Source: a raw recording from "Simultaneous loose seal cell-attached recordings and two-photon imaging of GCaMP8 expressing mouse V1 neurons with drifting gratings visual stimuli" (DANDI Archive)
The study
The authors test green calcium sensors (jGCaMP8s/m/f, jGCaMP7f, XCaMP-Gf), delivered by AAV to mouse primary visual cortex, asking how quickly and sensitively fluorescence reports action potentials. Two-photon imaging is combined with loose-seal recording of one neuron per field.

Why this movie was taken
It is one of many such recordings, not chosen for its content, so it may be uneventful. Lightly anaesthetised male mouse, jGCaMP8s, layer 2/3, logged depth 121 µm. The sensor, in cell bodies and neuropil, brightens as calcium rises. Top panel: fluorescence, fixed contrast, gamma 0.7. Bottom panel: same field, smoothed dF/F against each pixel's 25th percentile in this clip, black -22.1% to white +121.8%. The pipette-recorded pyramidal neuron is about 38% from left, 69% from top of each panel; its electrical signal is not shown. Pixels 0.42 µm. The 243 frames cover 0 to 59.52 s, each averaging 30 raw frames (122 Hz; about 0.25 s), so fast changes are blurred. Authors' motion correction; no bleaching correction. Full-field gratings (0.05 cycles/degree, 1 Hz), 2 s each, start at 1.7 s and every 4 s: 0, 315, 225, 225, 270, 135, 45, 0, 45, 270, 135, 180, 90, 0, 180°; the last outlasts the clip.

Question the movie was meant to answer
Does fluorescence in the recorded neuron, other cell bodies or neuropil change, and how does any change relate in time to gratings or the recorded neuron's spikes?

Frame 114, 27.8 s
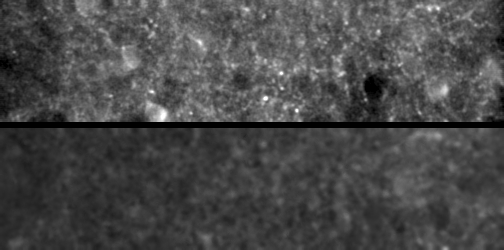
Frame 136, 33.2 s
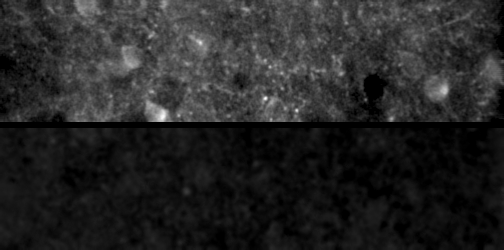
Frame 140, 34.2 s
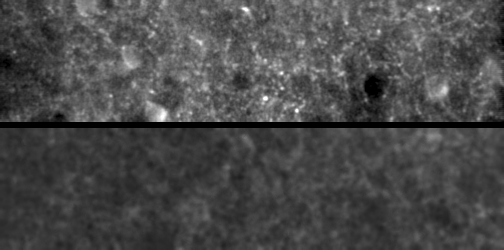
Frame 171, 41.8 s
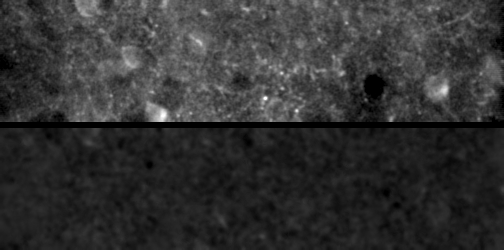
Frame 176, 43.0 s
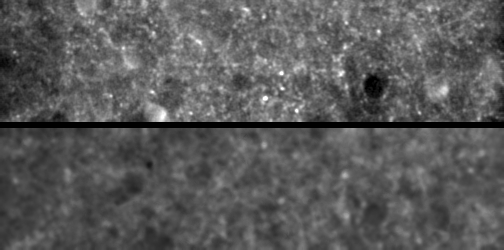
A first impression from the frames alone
Recorded neuron starts firing from the neuropil floor and bursts hardest while the shared signal is low. Seen: its soma stands out at 33.7 s over neuropil still below baseline, and peaks near 78% at 37.4 s over quiet neuropil before the 270° grating. The pipette log supports both (three spikes at about 33.6 s, eight from 37.1 to 37.5 s). It shows no clear rise in the strong neuropil bouts at 19.4 and 50.7 s. Established knowledge: under anaesthesia, layer 2/3 spiking is usually concentrated in up-states. Inference: firing against the population could reflect private input, disinhibition when the network is quiet, intrinsic excitability, or mechanical effects of the pipette. The 33.6 s spikes may instead be an early part of the following rise.

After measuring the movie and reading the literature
One neuron's biggest burst came while neuropil was dim
In a lightly anaesthetised mouse visual cortex, one recorded neuron fired its largest burst (1 of its 7 spike groups) in a short lull of the surrounding shared calcium signal, but over this minute its firing was not shifted to lulls by more than chance.

Tests that came out against a broader claim come first. The stated test, spikes against shifted spikes, finds no preference for low neuropil in this minute: 7 spike groups average percentile 0.47, not below chance. The full-session version, membrane potential and seal data could not be examined.

What is seen is sound. At 33.7 s the soma stood at +22% over neuropil at -7 to -9%, one frame after a deep minimum; at 37.1-37.6 s it reached 55-67% (about 75% in its core) while neuropil was about +2%, against a clip median of 10%. Pipette spikes predict the trace, and motion and saturation are negligible. In the strong bouts at 19.4 and 50.7 s the soma only follows its surroundings. So 2 of 7 groups, holding 11 of 22 spikes, are in the lowest third of neuropil and none is in the top third. The burst is near the baseline level, not the floor, and at least two other cells and a process lit up between 36 and 38 s, so the cell was not firing alone.

In four other pyramidal recordings no cell fires at lower neuropil than chance, and 1 of 11 large bursts falls in low neuropil. The fast-spiking cell fires with neuropil.

A different tendency appeared in pooling: neuropil is higher 0.25 s after than 0.5 s before in 40 of 56 spike groups (family-wise p=0.001). I chose that lag after seeing the data. It is 4 of 7 in the main cell (p=0.13), significant alone in 2 of 5 cells, both with another sensor, and stimulus locking is not fully removed under one timing convention. The 33.6 s triplet fits it, since neuropil turns up in the same or next frame, as at other gratings. The 37 s burst does not: neuropil stays flat until about 0.75 s later. My first pooling had omitted that burst.

Thus the first reader's hedge, that the 33.6 s spikes are an early part of the following rise, is the better reading of that event, with 0.25 s averaging too coarse to prove order. The 37 s burst remains one unexplained burst in a lull. Private input fits; disinhibition has no support here; a pipette effect is untested.

The source passages read treat neuropil as contamination. The nearest opened paper already describes soloist-to-chorister diversity of pyramidal cells in mouse V1. What is left is one example in one cell, hence the low score.

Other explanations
1. Soloist cell or private input: cannot be excluded, about 0.45 as a component (overlaps with the best explanation). For: no own rise in the two strongest bouts, 8-spike burst in a lull. Against: 58.3 s spikes at percentile 0.63, overall rank at chance. 7 groups cannot decide it.
2. Active anti-coupling or disinhibition when the network is quiet: about 0.08. It predicts spikes below chance neuropil; not found in the main clip or in any of 4 other pyramidal movies. Low power: 3 to 19 groups per cell.
3. Pipette or seal effect: about 0.1, untested. For: 17 of 22 spikes cluster in 4 s (record). Against: no in-plane movement, fluorescence returned to neuropil level by about 41 s (a check plot), similar bursts in other recordings, other cells active at the same time.
4. Imaging artefact: below 0.02; pipette spikes match the soma signal.
5. 45 degree grating response: about 0.1. The 35.1 and 35.4 s spikes lie inside that grating, but the 25.7 s one gave none and the largest burst came in the blank (record).

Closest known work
Nearest: PMC6557841 (opened): mouse V1 superficial layers; pyramidal cells range from soloists to choristers in calcium imaging, yet under anaesthesia their membrane potential is tightly coupled to ECoG. Same tissue and question; differs in using pairwise calcium correlation and ECoG rather than loose-seal spikes against neuropil. Left as new: only a single-cell, single-burst example.
PMC5519560 (opened): neuropil in L2/3 V1 is coherent over 200 µm, more so under light anaesthesia, and more reliable than somata; no pipette spikes against neuropil level in the passages read.
PMC4826437 (opened): V1 membrane potential follows LFP; different population signal.
PMC5911487 (opened): evoked single-cell spiking in V1 L2/3; neuropil timing not addressed in the passages read.
PMC3527822, PMC4492006, PMC13171287, PMC6450901, PMC4338011 (not opened; abstracts only): cortical state and diversity of population coupling.

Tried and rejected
Cannot be run here: spike-triggered neuropil over the full session, membrane potential, seal resistance and pipette pressure.
Rejected: general anti-correlation of this cell's spikes with neuropil (chance level); motion, repeats and saturation, though axial focus was not measured; neuropil bleed-through into the soma (+32 and +72% residual against near zero in strong bouts); nearby dendrites making the pooled rise (distant pixels agree).
Not settled: stimulus locking. Shifts by 4-s multiples leave the -0.5 to 0 s rise at p<0.001 with mid-frame labels, but 0.03 with start-of-frame labels (0.057 without the main movie), and few such shifts exist.
Averaging: 0.25 s frames blur order below about 0.2 s and spike times are rounded to 0.1 s, so "spikes at 33.6 s before the rise" may be simultaneous. Best soma fits need 0.08-0.20 s relative to start labels (0.14 s in both movies of this mouse), favouring mid-frame labels. Blur cannot create the 37 s dissociation, which lasts at least three frames. The 25th-percentile baseline makes "below baseline" a display convention. The 60 s excerpt was not chosen for content but holds about 37% of the raw frames.

